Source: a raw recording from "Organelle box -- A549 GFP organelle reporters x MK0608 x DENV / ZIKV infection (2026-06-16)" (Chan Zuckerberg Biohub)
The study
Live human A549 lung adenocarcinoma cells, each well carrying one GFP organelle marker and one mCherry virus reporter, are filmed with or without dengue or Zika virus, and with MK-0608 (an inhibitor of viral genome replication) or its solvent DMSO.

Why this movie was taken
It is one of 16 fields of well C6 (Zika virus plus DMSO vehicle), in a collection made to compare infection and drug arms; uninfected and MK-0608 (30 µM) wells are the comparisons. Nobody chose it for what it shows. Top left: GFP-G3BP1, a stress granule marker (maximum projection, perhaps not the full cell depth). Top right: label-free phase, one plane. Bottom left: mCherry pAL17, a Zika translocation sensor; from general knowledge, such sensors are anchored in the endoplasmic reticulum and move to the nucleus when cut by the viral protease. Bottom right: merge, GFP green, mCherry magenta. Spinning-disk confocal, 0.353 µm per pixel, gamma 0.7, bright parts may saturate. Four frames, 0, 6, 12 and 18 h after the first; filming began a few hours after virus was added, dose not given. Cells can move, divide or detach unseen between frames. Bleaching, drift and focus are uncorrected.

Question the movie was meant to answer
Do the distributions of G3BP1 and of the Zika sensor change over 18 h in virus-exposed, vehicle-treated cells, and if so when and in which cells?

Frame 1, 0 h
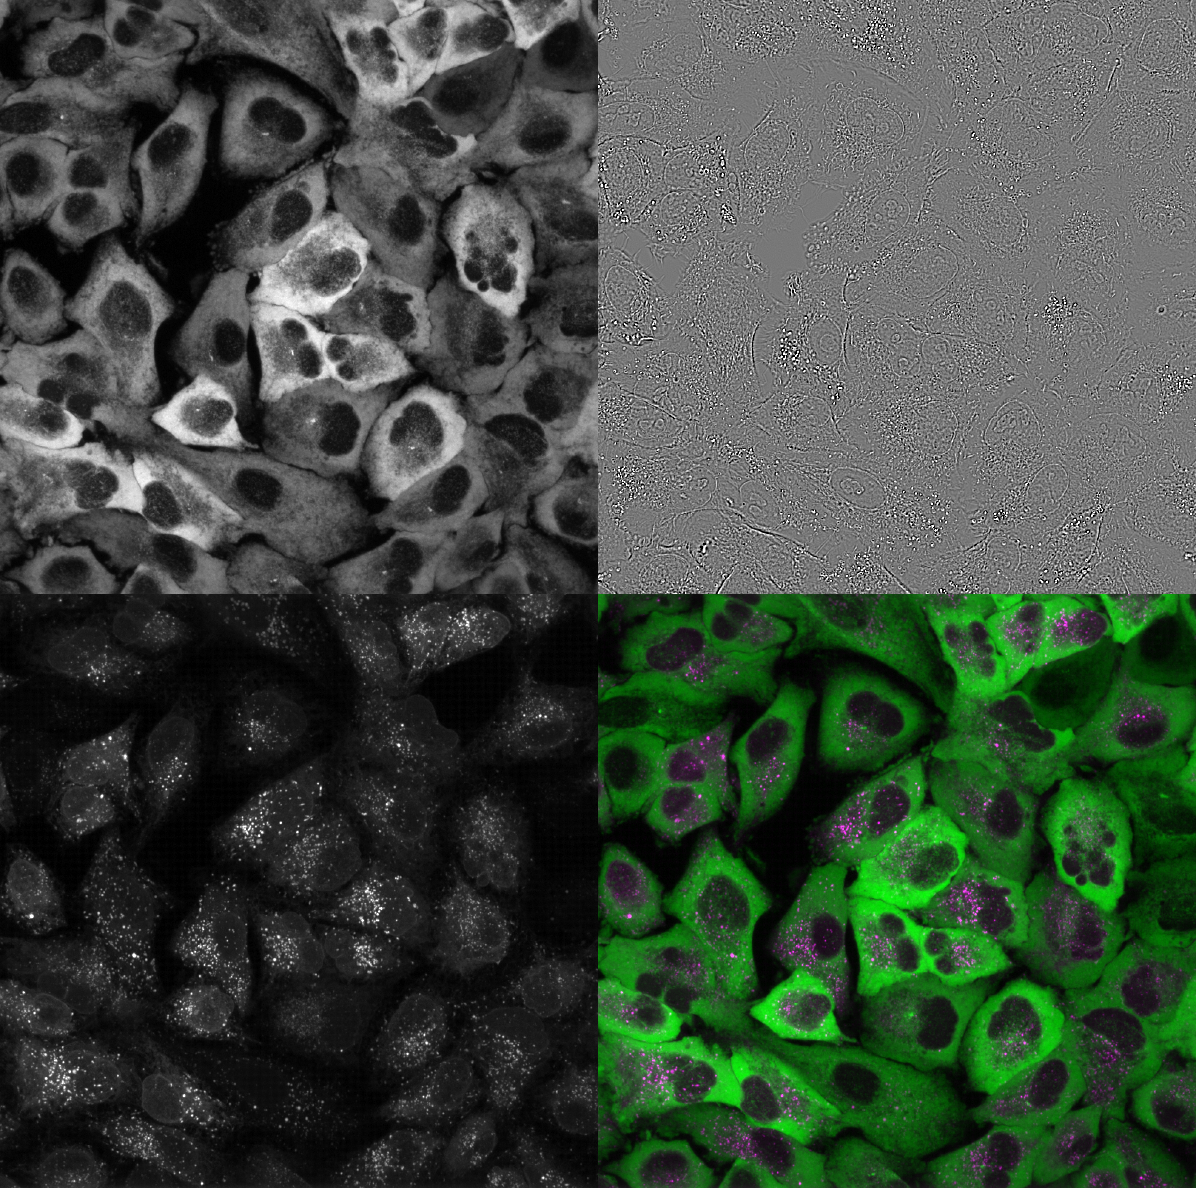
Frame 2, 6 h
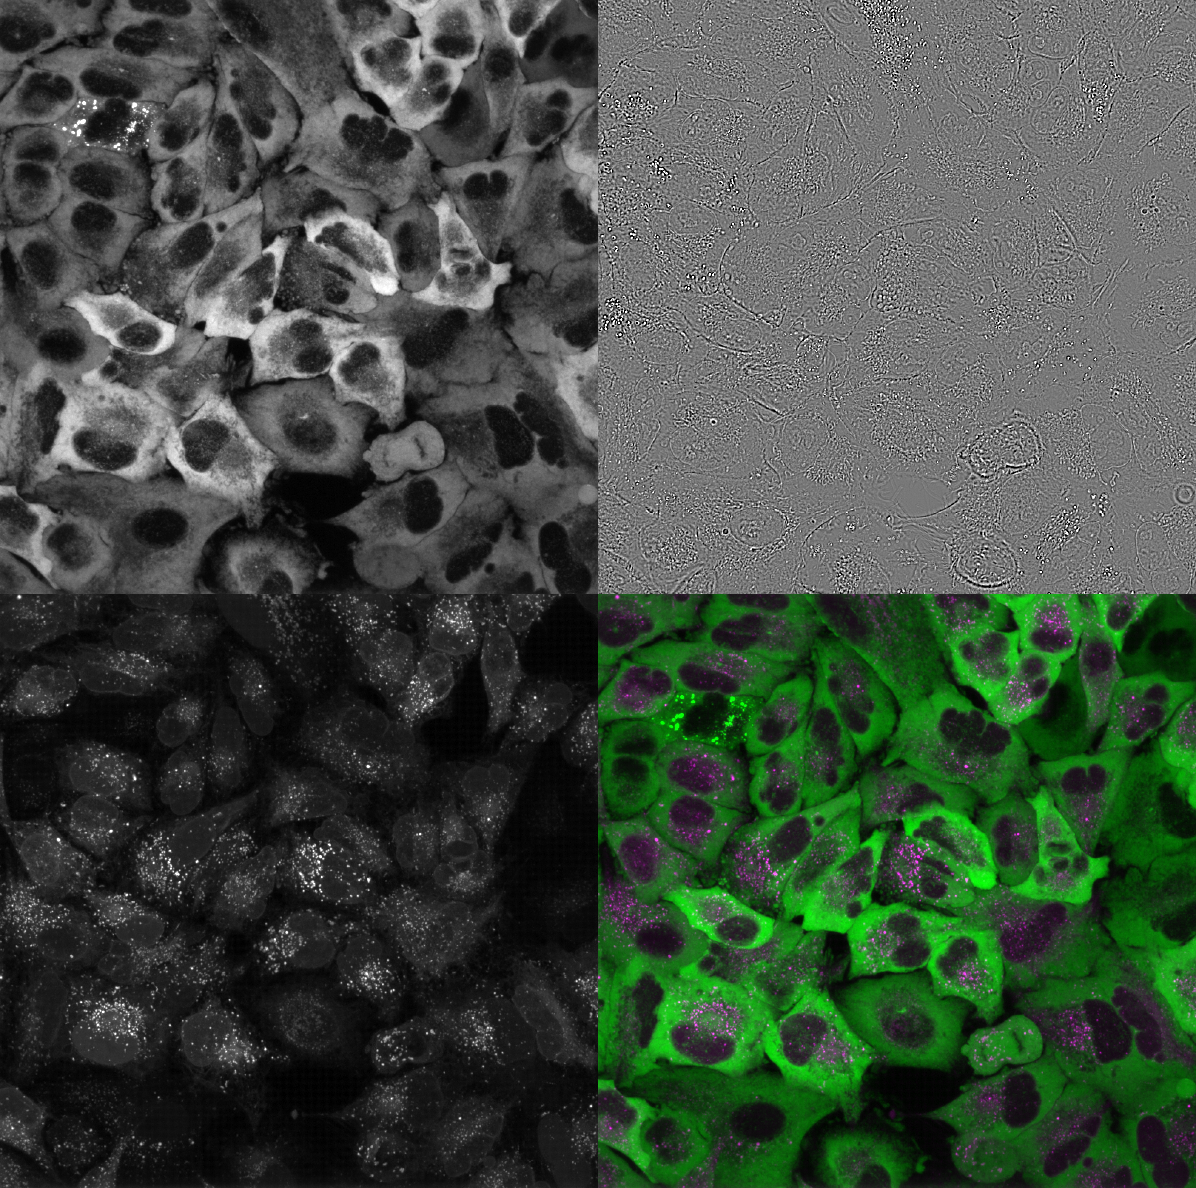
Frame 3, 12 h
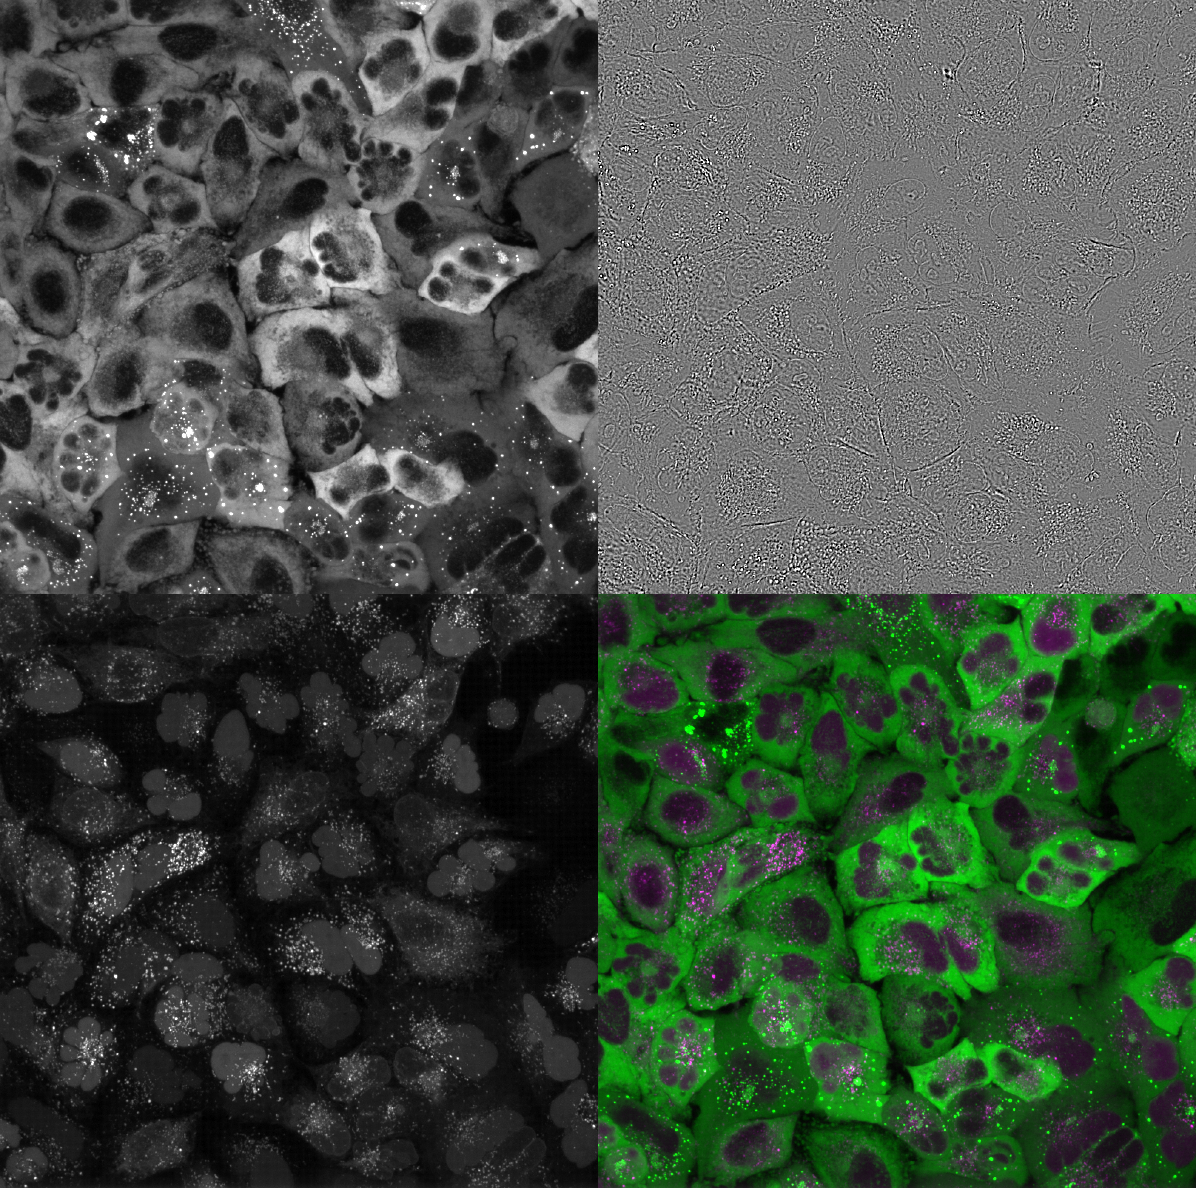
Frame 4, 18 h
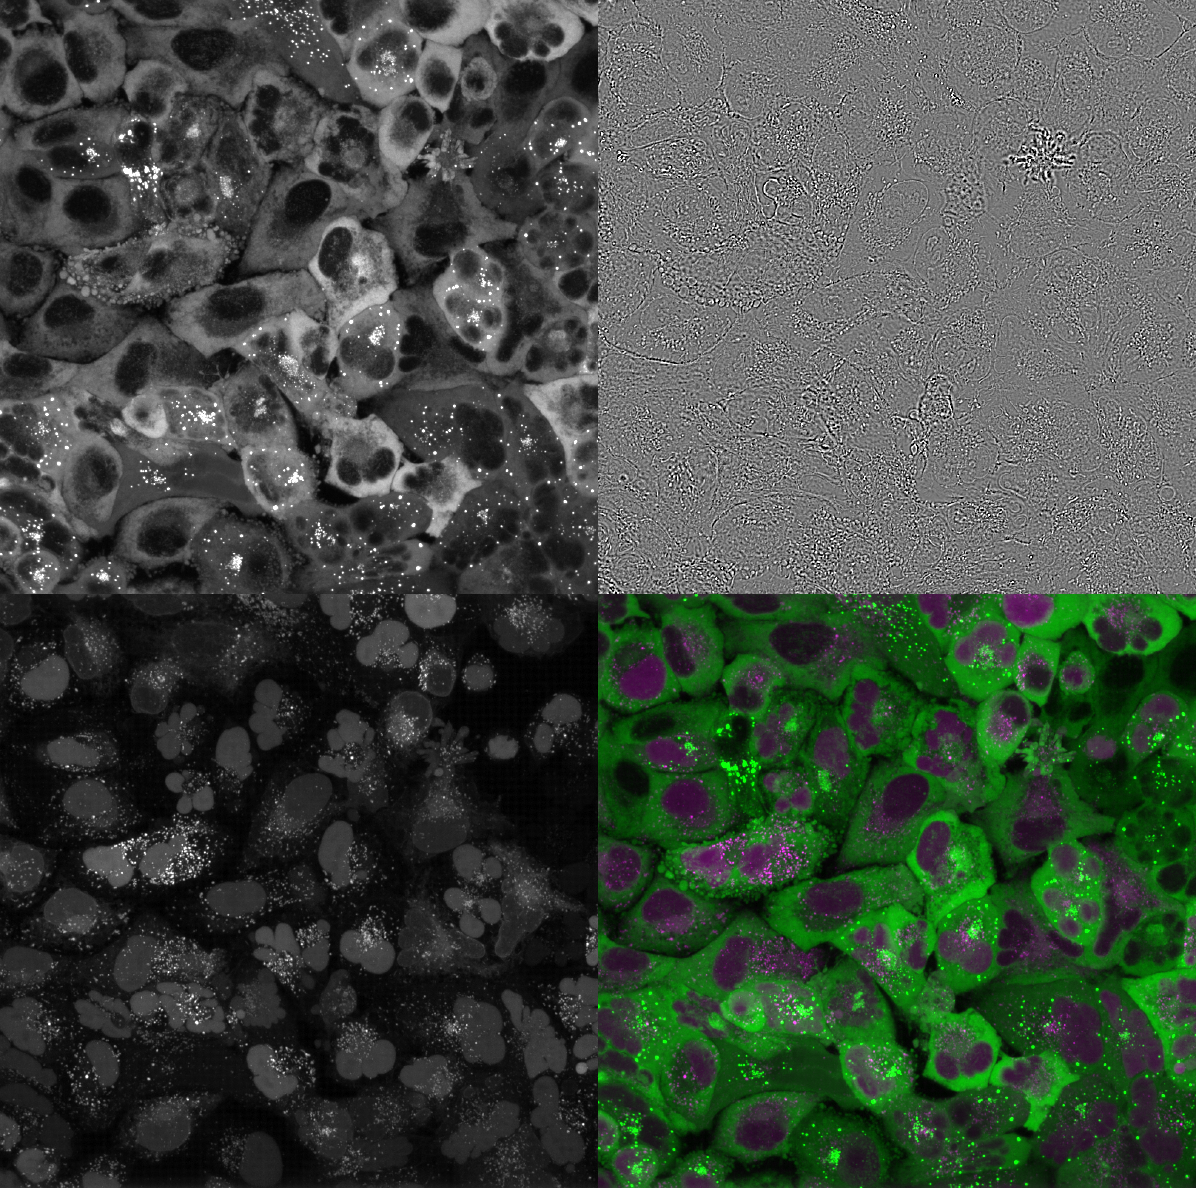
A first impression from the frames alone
Rosette nuclei surround a cytoplasmic hub as viral protease becomes detectable. At 12 h several nuclei appear as many small round lobes ringed around a G3BP1-containing cytoplasmic centre, and many of these nuclei hold the sensor. The notes record fewer in uninfected fields. Zika factories and a microtubule cage at the organising centre could indent one nucleus into lobes (inference). Mitotic slippage with micronucleation, or cell fusion, would give similar profiles in a projection. The geometry, with lobes facing a common hub, favours a pulling or pushing process centred there. One rosette at 0 h shows the form is not exclusively late.

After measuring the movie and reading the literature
More petal-shaped nuclei in one Zika-infected well
In two fields of one Zika-exposed well of human lung cells, nuclei scalloped into five or more lobes around a patch of cytoplasm were counted 32 times at 12 and 18 h of filming, against 3 times in two uninfected fields, but what shapes them was not tested.

What cannot be settled comes first. There is one well per arm, no DNA, lamin, microtubule or viral stain, and no cell followed from oval nucleus to rosette. Cause and mechanism are untested.

What is seen: A549 nuclei are often dented, and in the Zika-exposed, vehicle-treated field many become flower-like by 12 h, with five or more lobes facing a patch of cytoplasm. The scalloped outline appears both as holes in GFP-G3BP1 and as mCherry-filled nuclei. Projection limits the geometry: cytoplasm over a cupped nucleus can mimic separate petals, and in mCherry several rosettes are continuous, some running beneath the hub. A scalloped cup fits as well as a ring of lobes.

I scored shuffled GFP tiles and decoded them. At 12 and 18 h together, 16 Zika-DMSO tiles from two fields held 32 rosettes, 16 Zika-MK-0608 tiles held 8, and 16 uninfected tiles held 3. At 0 h there were 2 and 1 in the Zika-DMSO fields and 1 in a drug field. Blinding was incomplete, persisting cells count twice, and 6 h was not scored. An automated shape measure found no arm difference, but it also failed on visible rosettes.

At rosette positions in the main movie, chosen by eye, the sensor was nuclear at 11 of 13 (12 h) and 8 of 9 (18 h), against 22/92 and 37/87 other profiles; at 0 h, 0 of 2. The link is not exclusive: many sensor-filled nuclei are oval, and rosettes occur without nuclear sensor in uninfected cells. Drug-treated infected fields at 18 h had 5 rosettes against 16 in untreated infection at 12 h, at similar sensor levels, but all 5 were in one field that equals C6_13. A drug effect on shape is not shown.

The bay faced by the lobes holds mCherry puncta and sometimes a round G3BP1-containing disc. The nearest paper opened, PMC8699624, describes a toroidal Zika viroplasm at the centrosome with the neighbouring nucleus bent into a bean. The rosettes may be an extreme of that indentation, in cells that already bay towards a G3BP1 spot when uninfected. That is inference. Failed mitosis with micronucleation remains open: Zika mitotic faults are published (abstracts), and six-hour gaps could hide them. One C6_13 rosette present at 12 and 18 h argues against rapid apoptosis in that cell only.

Ten searches found no report of multi-petalled nuclei in Zika infection. This extends a known distortion, in two fields of one well. Replicate wells, with DNA dye and lamin imaged in 3D every 15 minutes, are the needed tests.

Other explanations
1. Mitotic slippage or aberrant mitosis with micronucleation (about 25%). For: Zika mitotic faults are published in neural progenitors (abstracts); mitotic cells are visible; 6 h gaps hide mitoses. Against: petals mostly touch in mCherry and face one side. Not excluded; needs tracking and DNA.

2. Baseline lobulation, well or density difference, or scorer bias (about 20%). For: rosettes at 0 h and uninfected; one well per arm; incomplete blinding. Against: uninfected fields also crowd by 12-18 h yet give 3 against 32; rosettes track sensor within the main field, although those positions were not chosen blind.

3. Apoptotic fragmentation (about 5% as main cause). For: dying cells at 18 h. Against: many rosette cells are spread; one C6_13 rosette near (565,440) is present at both 12 and 18 h.

4. Cell fusion (under 5%). Pieces are small and no large syncytia were noticed; cell membranes were not labelled. Rivals can coexist.

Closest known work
Nearest, opened at passages: PMC8699624. Zika in SNB19 astrocytoma cells; compact toroidal viroplasm beside the nucleus, organised by the centrosome with microtubules at core and surface; nucleus 'typically distorted into a concave bean-like shape' (cites its Figure 1 and Movie S1, not viewed). Same: nucleus bent round a juxtanuclear hub. Left as new: five or more petals rather than one concavity, in A549, with a live sensor readout per cell; no proof here that the hub is a viroplasm.

PMC13288479 (opened at passages): asymmetric viral vesicle clusters and aggresomes in cells including A549; the terms searched gave no passage on lobed nuclei; figures not seen.
PMC13517270 (opened by search terms): NS3-driven compartment; no match for distorted nuclei.
Abstracts only: PMC12968617 (vimentin cage in dengue/Zika); PMC7354628 (NS2B3 cleaves nucleoporins); PMC9093132 and PMC5180086 (Zika mitotic faults); PMC516025 (cytoskeleton and lobulated granulocytic nuclei, no virus).

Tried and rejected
Automated solidity of sensor-filled nuclei: no arm difference. It failed its positive control (visible rosettes were merged, missed or smoothed), so it is neither support nor a valid negative.
GFP-hole segmentation: splits petals and includes cell-edge gaps; used only for sensor ratios, whose denominators are therefore profiles, not cells.
Same-position strips at 0-18 h: cells move too far before 12 h to follow an oval nucleus into a rosette.
Display and saturation: GFP saturated fraction at most 0.44%, contrast fixed across movies; cannot make petals.
Projection: in GFP, bright cytoplasm above or below a nucleus can fill its centre and notches, so a deeply cupped nucleus with a scalloped rim can look like a ring of separate petals. In mCherry several rosettes look continuous, some extending under the hub. The scalloping is in both channels; separateness and a true ring are not established.

